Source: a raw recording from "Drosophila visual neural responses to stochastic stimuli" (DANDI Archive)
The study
The authors altered ion channel expression in single cell types of the fly's motion-detection circuit, to ask how the timing of excitatory and inhibitory inputs bears on speed tuning. T4 (light edges) and T5 (dark edges) are direction-selective neurons that compare signals from neighbouring points in space.

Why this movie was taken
It is one of many recordings and was not chosen for what it shows. Going by its label, it is a genetic control: a slo overexpression transgene with no target cell type. The optic lobe of a living female Drosophila was imaged by two-photon microscopy (930 nm); T4 and T5 carry GCaMP6f, brighter when calcium rises. Left: fluorescence. Right: dF/F against each pixel's 25th percentile in this clip, black -100%, white about +2005%. The session included random gratings, but what was shown during this clip is not stored. 195 frames, 0 to 59.69 s, about 0.31 s apart, each averaging 4 raw frames (1-780 of 12762); times assume 13 Hz. Scale not recorded. Frames were already motion-corrected: 410 raw frames were moved back by over 8 px, leaving black margins and jumps. Margins can distort the baseline, so edges in the right panel may be artefacts. Stripes or uniform flicker are probably stray stimulus light. Bleaching is uncorrected.

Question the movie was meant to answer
How does calcium in T4 and T5 vary over time and across the field during a visual-stimulus session in this control fly?

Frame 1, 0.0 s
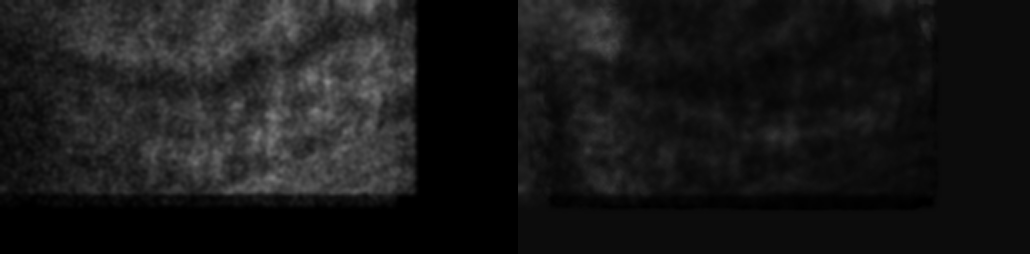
T4 and T5 are the fly's first strongly direction-selective neurons. T4 dendrites in medulla layer 10 and T5 dendrites in the first lobula layer each combine excitatory and inhibitory inputs from neighbouring points in space, and the relative timing of those inputs sets the direction and speed a cell prefers. Both types send axons to the lobula plate, where four layers each receive one preferred direction. GCaMP6f reports the calcium that follows depolarisation. The slo gene encodes the BK calcium-activated potassium channel, but with no target cell type the transgene should stay largely silent, so this fly should show near-normal circuit activity.

At the start the labelled neuropil appears fairly quiet. Mottled GCaMP6f signal, consistent with densely packed neurites and terminals, lies on both sides of a dim curved band that is probably a sparsely labelled boundary between layers or neuropils; the frame does not identify which. Because true depth is not recorded, "deep" here means only the side of the band toward the oblique fibres, and "superficial" the other side. Most of the tissue sits near its own baseline calcium, with faint raised spots on the deep side. The brighter corner patch could be local activity, but the tissue is displaced here, so a distorted baseline could also explain it. No stimulus response can be inferred yet.

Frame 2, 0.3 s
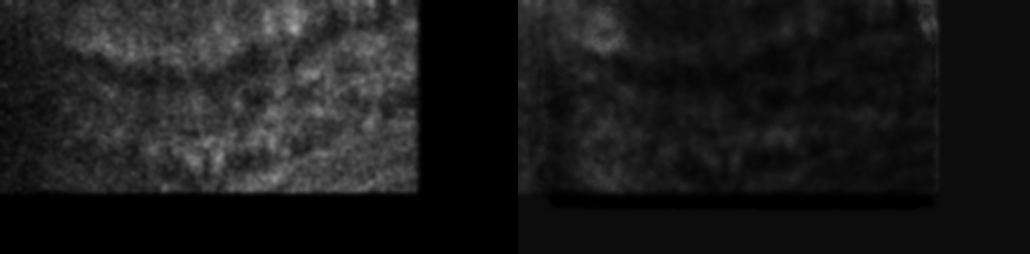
T4 and T5 arbors brighten briefly, most clearly superficial to the dim band. Mean fluorescence there rises by about 14%, against about 2% variation between later quiet frames, and one spot near the band gains about half its brightness. Tissue deep to the band gains less, roughly 4–11% by region, so stray light spread evenly over the field would not explain the pattern. The speed fits GCaMP6f, which typically rises within about a tenth of a second. Two of four other control flies in this dataset also brighten clearly at this moment, which suggests a shared event as recording or stimulation begins; a small plane shift could add to it. The rise is slight and diffuse, so no single arbor can be said to have fired.

The raised corner patch persists but now looks more compact. Real activity in a few terminals remains possible, but so does a baseline distorted by tissue displacement. The dim band is sharper and keeps its curve, which supports its being an anatomical gap with few labelled neurites rather than a strip of quiet cells.

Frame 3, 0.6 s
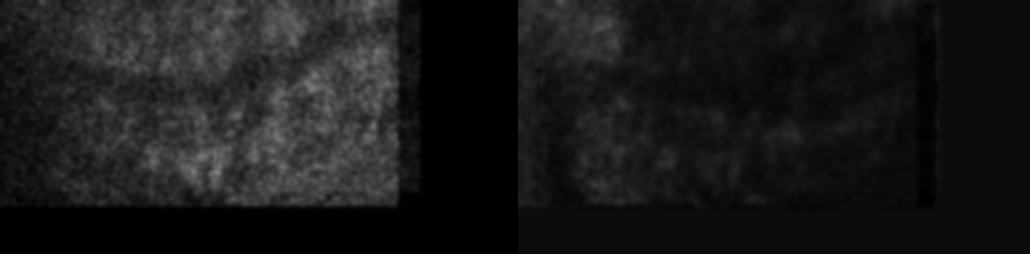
T4 and T5 let most of that brief rise subside within a third of a second. Superficial to the dim band, mean fluorescence falls most of the way back and the spot near the band loses its gain, as GCaMP6f would after a short calcium rise, since it decays over a few hundred milliseconds. Averaging of misaligned frames blurs fine detail here, but blur alone would not lower the regional mean. A cluster of neurites deep to the band stays about as bright as in the last frame, through longer-lasting calcium or because it has come into focus.

The image edge has shifted, with a faint strip left where only some of the averaged frames had tissue, so the mottling cannot be matched arbor by arbor. Brain movement, perhaps from muscle contraction, or an alignment error could cause this. The raised corner patch is now broader, with a straight, abrupt side that arbors would be unlikely to form, which favours a distorted baseline over the active terminals considered earlier.

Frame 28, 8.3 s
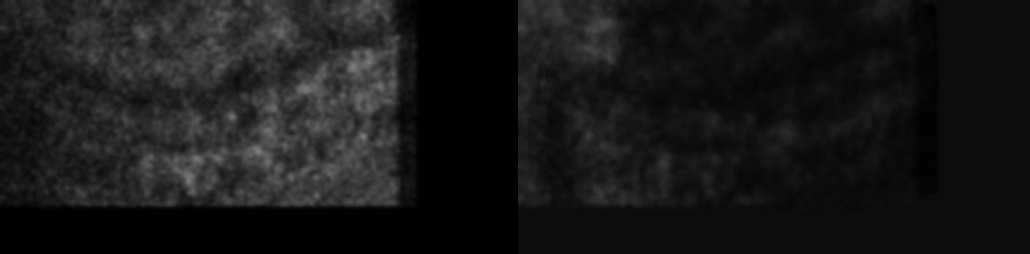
T4 and T5 go about eight seconds without a coordinated calcium rise. Fluorescence on both sides of the dim band settles slightly and then stays low. The largest exception is a compact group deep to the band, which gains roughly a third at 4.6 s and less at 5.2 s; changes this small and brief cannot be separated from jitter of the plane. Four other control flies in this dataset are quiet from about 2 to 8 s as well, so this span is more likely an interval with little effective stimulation than a failure of these arbors to respond.

From about 1.8 to 5.8 s the arbors are better resolved: thin neurites appear crossing the tissue deep to the band, with dim pockets between them and slanting fibres below. They are probably columnar T4/T5 processes threading among unlabelled cells. They blur again by 8.3 s, as the partly filled edge strip returns, so movement within the averaged frames explains this better than calcium.

A small bright point just deep to the band keeps a steady intensity throughout, as a labelled structure would. The corner patch keeps its straight side, as a distorted baseline would.

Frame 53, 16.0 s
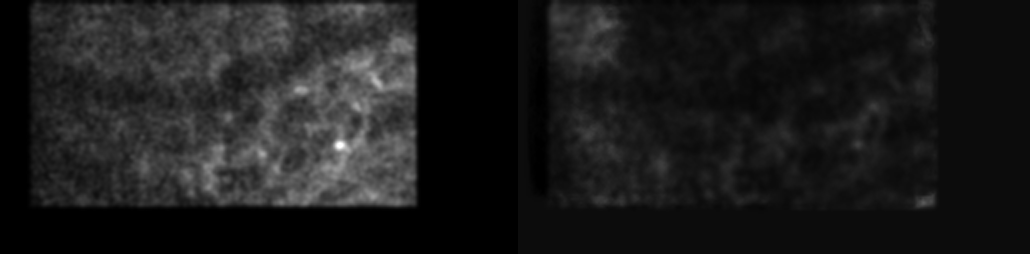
T4 and T5 arbors now fire strongly, first in scattered patches and then in a wave. From 8.9 s, neurites deep to the dim band near the oblique fibres brighten; by 9.5 s patches superficial to the band flare, peaking near 10 s, and a compact varicosity just deep to the band follows. The four other control flies compared also become active between about 8 and 10 s, so a shared visual stimulus is a better explanation than spontaneous firing. Raw fluorescence rises in the corner patch too, so real responses ride on its distorted baseline.

At 11.7 s a group of terminals lights at the far end of a strip deep to the band. Its neighbours brighten in turn, each step about the same size, and by 13.2 s the activity has swept along the strip to near the oblique fibres, with the start already dark. Tissue beside the strip holds position, and superficial patches brighten roughly in step at 12.6–13.2 s. Neighbouring columns view neighbouring points in space, so a moving edge or bar probably drove them in order; similar sweeps occur at this time in the other flies. The strip just under the band brightens only about a fifth as much, so the response is confined to one layer-like strip.

The wave is fading by 13.5 s as the oblique fibres sharpen, so a plane shift may add to the loss. From 14.5 to 16.0 s little remains except a bright point deep to the band, which was much dimmer before 9 s and so probably holds raised calcium, although focus also varies.

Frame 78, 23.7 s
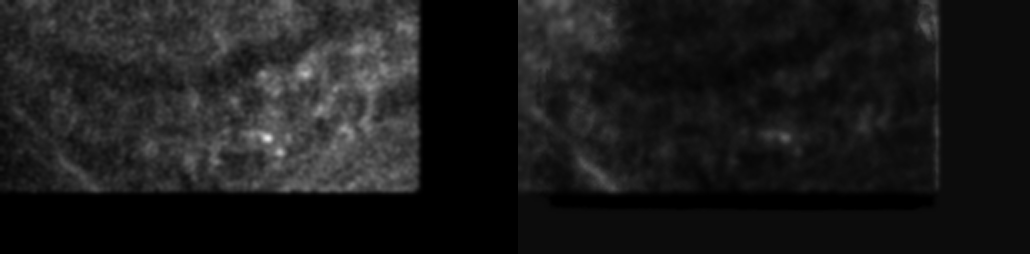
T4 and T5 activity stays sparse and moves between sites. Just deep to the dim band, at the cut edge of the field, a varicosity or tight group of terminals brightens from about 18.2 s, peaks near 20.3 s and is nearly back to its earlier level by 21.8 s. A single GCaMP6f transient would normally rise and fall sooner, so calcium entry was probably sustained or repeated, although slow drift through focus could mimic this.

As it fades, several sites brighten at 22.2–23.1 s: a cluster deeper in the meshwork that still shows two spots at 23.7 s, swellings along the band's deep edge, and weaker patches superficial to the band. Sites on both sides rising within a second suggest shared drive, and some of the other control flies are active near 22 s too. The rise coincides with a tissue displacement, so it is less secure, and no ordered spread is visible. The straight neurite that appears far from it by 23.7 s is probably an axon or fibre brought into the plane, though calcium entry cannot be excluded.

The deep bright point stays well above its earlier level to about 18.8 s and then flickers downward. A fixed label alone would not change this much, so raised calcium in a small swelling, modified by focus, is likely.

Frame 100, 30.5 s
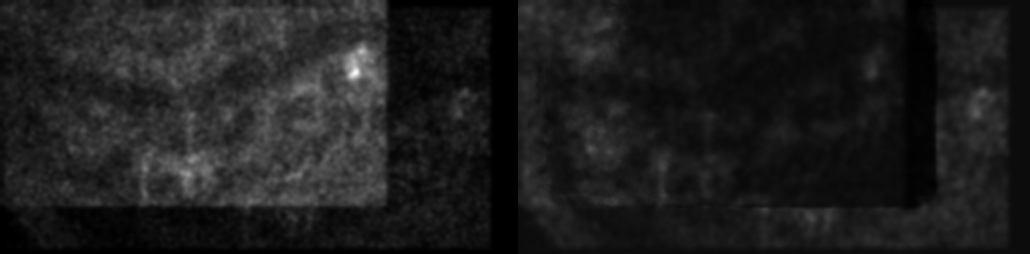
T4 and T5 now produce a second travelling response, a close repeat of the sweep at 11.7–13.2 s. Terminals light at 24.0 s at the same far end of the strip deep to the dim band, and the activity advances along it toward the oblique fibres, brightest at 24.6–25.2 s and fading by 25.8 s. The two sweeps cross the same place 12.3 s apart at about the same speed, and comparable sweeps occur at this time in the other control flies. A repeated moving stimulus crossing the retinotopic map is therefore the likely cause; tissue registered to the band does not move with the wave. By 25.5–26.2 s curved terminals near the cut edge and a superficial patch are also bright.

A different response follows. A compact, V-shaped group at a spot the wave had crossed brightens again from 26.5 s, peaks at 27.1 s and does not spread. By 28.3 s only two faint limbs remain, suggesting that calcium fell while the processes stayed in view. Oblique fibres sharpen at 27.1 s, so focus may exaggerate the flare.

From 28.6 s a varicosity just deep to the band glows and is still bright at 30.5 s. It lies some distance from the cut-edge site that peaked near 20 s, so these are probably different terminals. The spots in the dark margins at 30.5 s match displaced copies of these structures from a misaligned raw frame, so they are not new activity.

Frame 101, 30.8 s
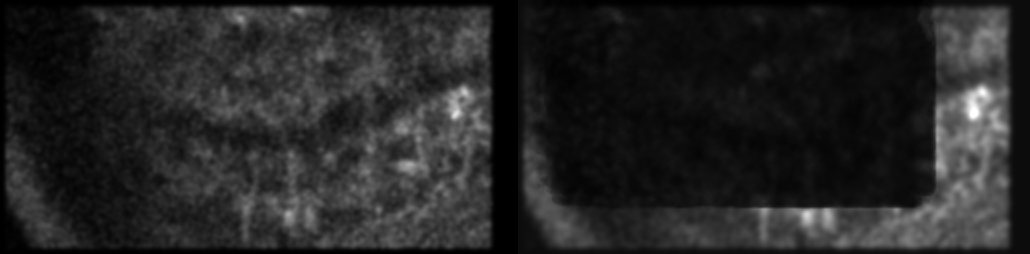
T4 and T5 do not suddenly become active around the lower and outer margins. The same arbors carry over: the varicosity just deep to the dim band is still bright in raw fluorescence, and the vertical neurites deeper in the meshwork keep their spacing and form. The varicosity's calcium has therefore probably stayed raised since about 28.6 s, longer than one brief GCaMP6f transient, through sustained or repeated depolarisation, though strong labelling could contribute. A small patch deep to it looks brighter, but one frame is too little to call a response.

These structures have all jumped together by about the same amount as the margins, so the brain probably held still while the alignment changed. Each pixel's baseline now mixes different tissue or empty margin, so low dF/F is poor evidence that an arbor is quiet, and raw fluorescence is the safer guide. The newly uncovered dim zone and slanting strip beside it are probably sparsely labelled tissue bordering another labelled region.

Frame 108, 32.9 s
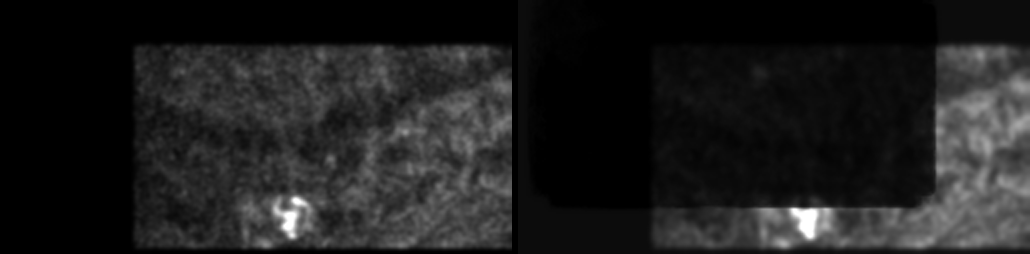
T4 and T5 activity passes from one set of arbors to another. Near the cut edge, the varicosity just deep to the dim band stays bright until 31.4 s, then dims stepwise and is lost in the meshwork by 32.9 s. Its calcium probably cleared once the sustained or repeated drive stopped.

Among the deep vertical neurites, a cluster brightens at 31.4 s and condenses into a few swellings by 32.0 s. It weakens by 32.6 s, then flares strongly within 0.3 s. Raw fluorescence rises far more there than in nearby tissue, so renewed calcium entry is likely. Matched to the band, the cluster lies at about the place where the V-shaped group flared at 27.1 s, so the same or adjoining arbors have probably fired again. The overlap between the two sites suggests local inputs, but not a travelling response.

From 32.3 s the field edge jumps while band and arbors nearly hold position, so real brain movement was probably corrected here, unlike at 30.8 s. Oblique fibres sharpen by 32.9 s, so a plane shift may contribute to both changes.

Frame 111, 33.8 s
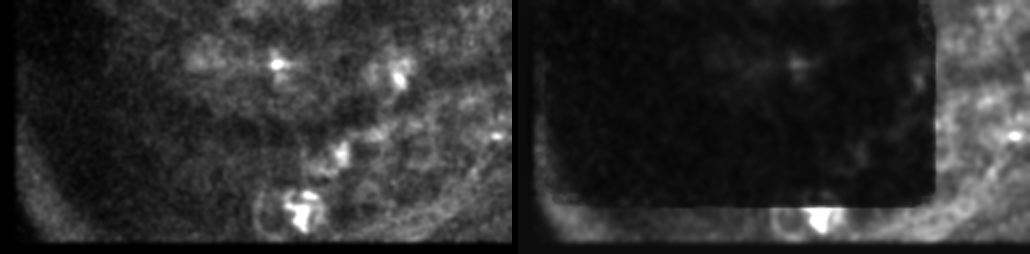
T4 and T5 arbors on both sides of the dim band now raise calcium within about half a second of one another, a broad response that engages several strips of tissue at once. The deep cluster keeps its hooked form and stays bright throughout, so its calcium has probably been held up by sustained or repeated depolarisation for about 0.9 s, longer than one brief GCaMP6f transient.

Superficial to the band, a patch of terminals brightens by 33.5 s and sharpens by 33.8 s, when a compact varicosity with short side branches also flares. Along the band's deep edge, a faint spot present since 32.9 s grows into a chain of swellings. These sites already lay inside the imaged tissue, so the returning margins did not simply uncover them. Activity in the four other control flies compared also climbs between about 32 and 33.5 s, so a shared stimulus reaching several columns is more likely than coinciding spontaneous inputs.

Most neuropil stays dim. A plane shift may exaggerate the gains, because a round outline beside the deep cluster also sharpens, and the 33.5 s frame blends differently aligned images.

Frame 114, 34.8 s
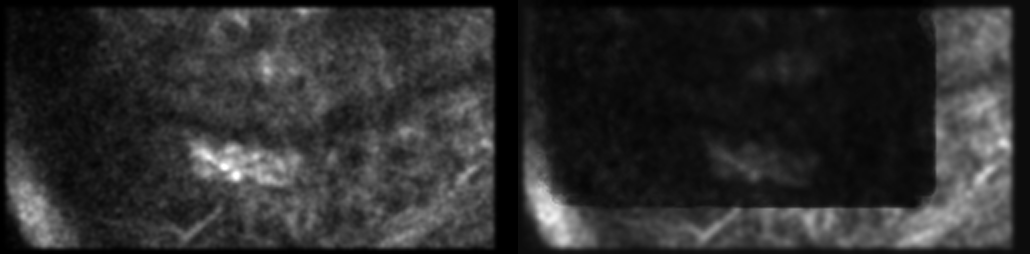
T4 and T5 activity now advances along the strip just deep to the dim band, away from the oblique fibres, opposite to the sweeps at 11.7–13.2 and 24.0–25.5 s. The chain lit at 33.8 s fades at its end nearest the fibres while neighbours farther along brighten at 34.2 s; by 34.5 s a dense group of branches glows beyond them, and by 34.8 s the activity reaches farther still. Measured against the band, the front moves by nearly equal steps, so tissue displacement does not create the advance. Because neighbouring columns view neighbouring points in space, a moving edge or bar probably depolarised them in turn; other control flies show sweeps in this order at this time.

This strip is not the one that carried the earlier sweeps, which lay deeper beyond a thin dark line. Each strip responds strongly to one direction of travel and little to the other. That is what adjacent lobula plate layers would do: layers 1 and 2 receive T4 and T5 preferring front-to-back and back-to-front motion (PMC5582866). The match to those layers is a guess.

Superficial to the band, the varicosity recruits neighbours by 34.2 s, then dims by 34.8 s. The deep cluster shrinks at 34.2 s and is essentially gone by 34.5 s, as calcium cleared or it left focus. A V-shaped neurite appears nearby at 34.5 s, so the plane has moved a little, but a tilted plane would not confine opposite sweeps to different strips.

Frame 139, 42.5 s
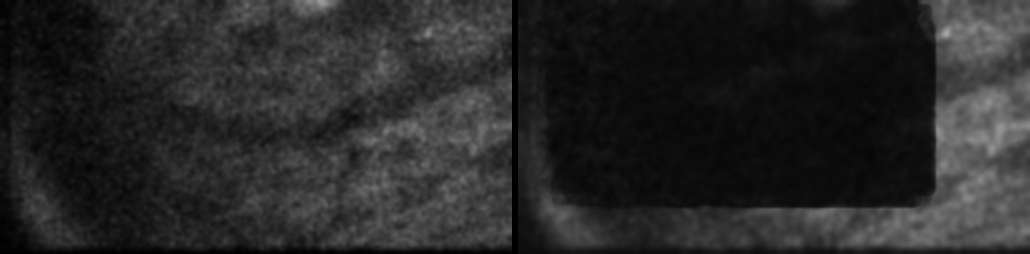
T4 and T5 finish the sweep and then fall back to sparse, local activity. In the strip just deep to the dim band the response carries on to its far end at 35.1–35.4 s and is dark by 35.7 s, a delay long enough for GCaMP6f to clear where the wave had passed. The V-shaped neurite vanishes and the corner tissue dims as well, so a plane shift probably adds to the drop.

A compact varicosity deep to the band appears at 36.9 s, on the side nearer the oblique fibres, and peaks by 37.5 s. It weakens into a small cluster of spots by 38.8–40.0 s, and little is left by 42.5 s. A decline this slow suggests repeated, weakening depolarisation, or a labelled swelling drifting out of focus. Because it lies back toward where the wave began, it does not look like that wave's continuation.

Superficial to the band, a separate small swelling flares at 40.0–42.2 s, peaking near 40.9 s, while the rest of the tissue stays quiet; at two seconds it too outlasts a single brief transient. Bright patches cut off by the field edge persist whenever that edge is in view, so they are probably strongly labelled structures. Elsewhere, T4 and T5 show no coordinated calcium rise.

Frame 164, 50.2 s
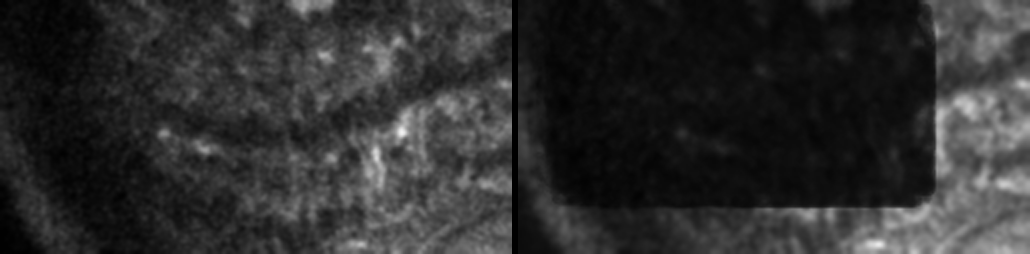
T4 and T5 leave their lull with another travelling response, a close repeat of the sweep at 33.8–35.4 s. At 45.8–46.2 s a branched group of terminals superficial to the dim band flares with sites just deep to it, on the side nearer the oblique fibres. From 46.2 to 47.4 s activity then runs along the strip just under the band, away from the fibres, each site dimming as the next lights. The two sweeps cross the same place 12.3 s apart at similar speed, and other control flies are swept at this time, so a repeated moving stimulus is the likely cause. The frame edges jump at 45.8 s while the band holds position, so brain movement was probably corrected, but the wave continues through well-aligned frames. The deeper strip brightens only about a fifth as much.

At the end of the sweep two swellings remain lit to 50.2 s, longer than the rest of the strip, through sustained depolarisation or labelled structures held in focus.

Nearer the oblique fibres, a beaded chain begins to brighten at 48.3 s and flares at 48.6–49.2 s. Its bright part shifts along the chain by 50.2 s, while vertical neurites beside and below it and patches superficial to the band brighten. This shift is slow and patchy, so it is not clearly a travelling response. Several columns were probably driven locally.

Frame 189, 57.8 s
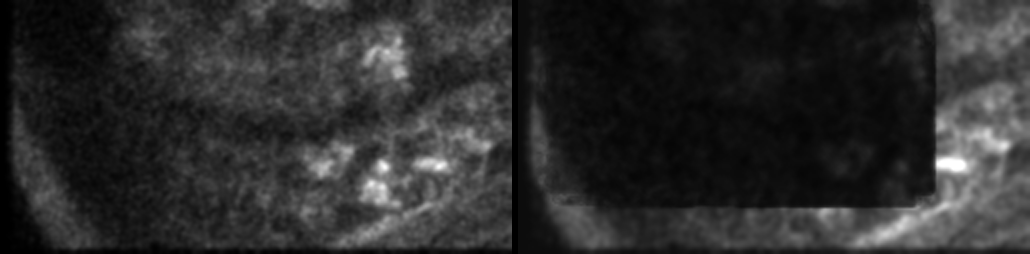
T4 and T5 quieten, then raise calcium at several sites on both sides of the dim band. The vertical neurites and beaded chain fade by 51.4 s, as a compact site superficial to the band flares. That site is gone by 52.6 s, and no strong activity appears through 56.6 s. The vertical neurites stay faintly visible at 54.2 s, so their dimming probably reflects calcium clearing as well as blur. A spot along the band's deep edge stays modestly bright, consistent with a labelled structure.

At 57.2 s small swellings deep to the band, near the oblique fibres, brighten first. By 57.5 s more deep sites and, faintly, a patch superficial to the band join, and by 57.8 s that clustered patch and several compact deep swellings outshine the surrounding meshwork. The sites keep their places as others are added, so this is recruitment across strips rather than a wave along one. All four other control flies also become active at about 57–57.5 s, which favours a shared stimulus over coincident spontaneous input. Oblique fibres sharpen too, so a plane shift may contribute. The dF/F contrast abruptly splits this active area, confirming that baseline artefact distorts response size there.

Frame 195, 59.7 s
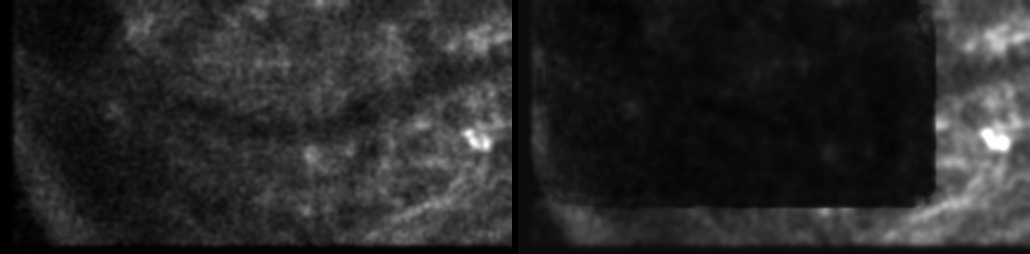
T4 and T5 arbors on both sides of the dim band extend the burst, then most clear their calcium within about a second. Superficial to the band, the first patch stays bright while separate patches farther along light up by 58.2–58.5 s; all fade by 59.4 s. Deep to it, the swellings nearest the oblique fibres dim after 58.2 s, as a V-shaped group toward the cut edge brightens to a peak near 58.8 s. A neighbouring cluster holds its form until 59.1 s, so this is not a clean travelling response. Staggered drive to several columns is likely, and because other control flies are active at the same time, a stimulus is the better explanation.

The V-shaped group dims, then flares again at 59.7 s while its neighbours fall, suggesting renewed local calcium entry. Blur in the intervening frames and a plane shift, as the oblique fibres fade, may deepen that dip. Its dF/F lies in the distorted corner, so raw fluorescence is the safer evidence.

Over the minute, this control's T4/T5 activity came as four travelling responses, two in each of two adjacent strips and in opposite directions, among briefer bursts that did not travel and scattered local transients.

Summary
T4 and T5 compare excitatory and inhibitory inputs from neighbouring points in space, and their calcium rises when those inputs depolarise them. Here most labelled neuropil stayed near rest between bursts. After a slight rise at 0.3 s, no convincing activity appeared until about 8.9 s, when patches on both sides of the dim band fired. From 11.7 to 13.2 s activity swept along a strip deep to the band, toward the oblique fibres, and it swept the same way again at 24.0–25.5 s. From 33.8 to 35.4 s, and again at 46.2–47.4 s, it swept the other way along the neighbouring strip just under the band. Between these, single sites fired: a varicosity peaked near 20.3 s, a V-shaped group at 27.1 s, another varicosity stayed bright from about 28.6 to 31.4 s, and a deep cluster flared from 32.9 s. A beaded chain and vertical neurites followed at 48.6–50.2 s, and a burst on both sides of the band began at 57.2 s. Brain movement and focus shifts may have exaggerated some changes.

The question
The movie answers this largely. Calcium in this control varied as four travelling responses of about 1.2–1.7 s, brief bursts in place, and local transients of under one to a few seconds, separated by quiet periods (about 2–8.3, 42.5–45.2 and 52.6–56.6 s). Across the field, each sweep stayed mainly in one strip, and in the clearest cases the neighbouring strip brightened about a fifth as much. The stimulus is not stored, but activity in four other control flies rises at nearly the same times (about 8–9, 11.5–12, 23.5–24, 32–33.5, 45–46 and 57–57.5 s), and in the three whose order was mapped, sweeps run in matching order. Most of these bursts are therefore probably stimulus-evoked; the isolated sites between them could still be spontaneous. The movie cannot measure speed tuning or separate T4 from T5. Alignment jumps distort dF/F, especially in the margins, so raw fluorescence is the better guide. One control cannot show an effect of slo.

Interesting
First, adjacent strips carried sweeps in opposite directions. They could be lobula plate layers with opposite preferences, such as layers 1 and 2, which receive front-to-back and back-to-front T4 and T5 (PMC5582866). I am confident of the sweeps and moderately confident of the layers. Anatomical layer markers, with edges of known direction, would test this.

Second, each sweep recurred 12.3 s later in the same strip and direction. The pair could be one stimulus repeated, or a light and a dark edge moving the same way, driving T4 and then T5. The interval is secure, its cause unknown. Recording T4 and T5 separately during edges of each contrast would tell them apart.

Third, the bursts at 9.5–10.5 and 57.2–59.1 s engaged both sides of the band without sweeping along a strip. They could reflect a full-field flash, or motion along an axis that crosses this optical section, which would not appear as a wave within it. Confidence is low. Volumetric imaging with a calcium-independent label during vertical motion and flashes would separate these and rule out focus shifts.

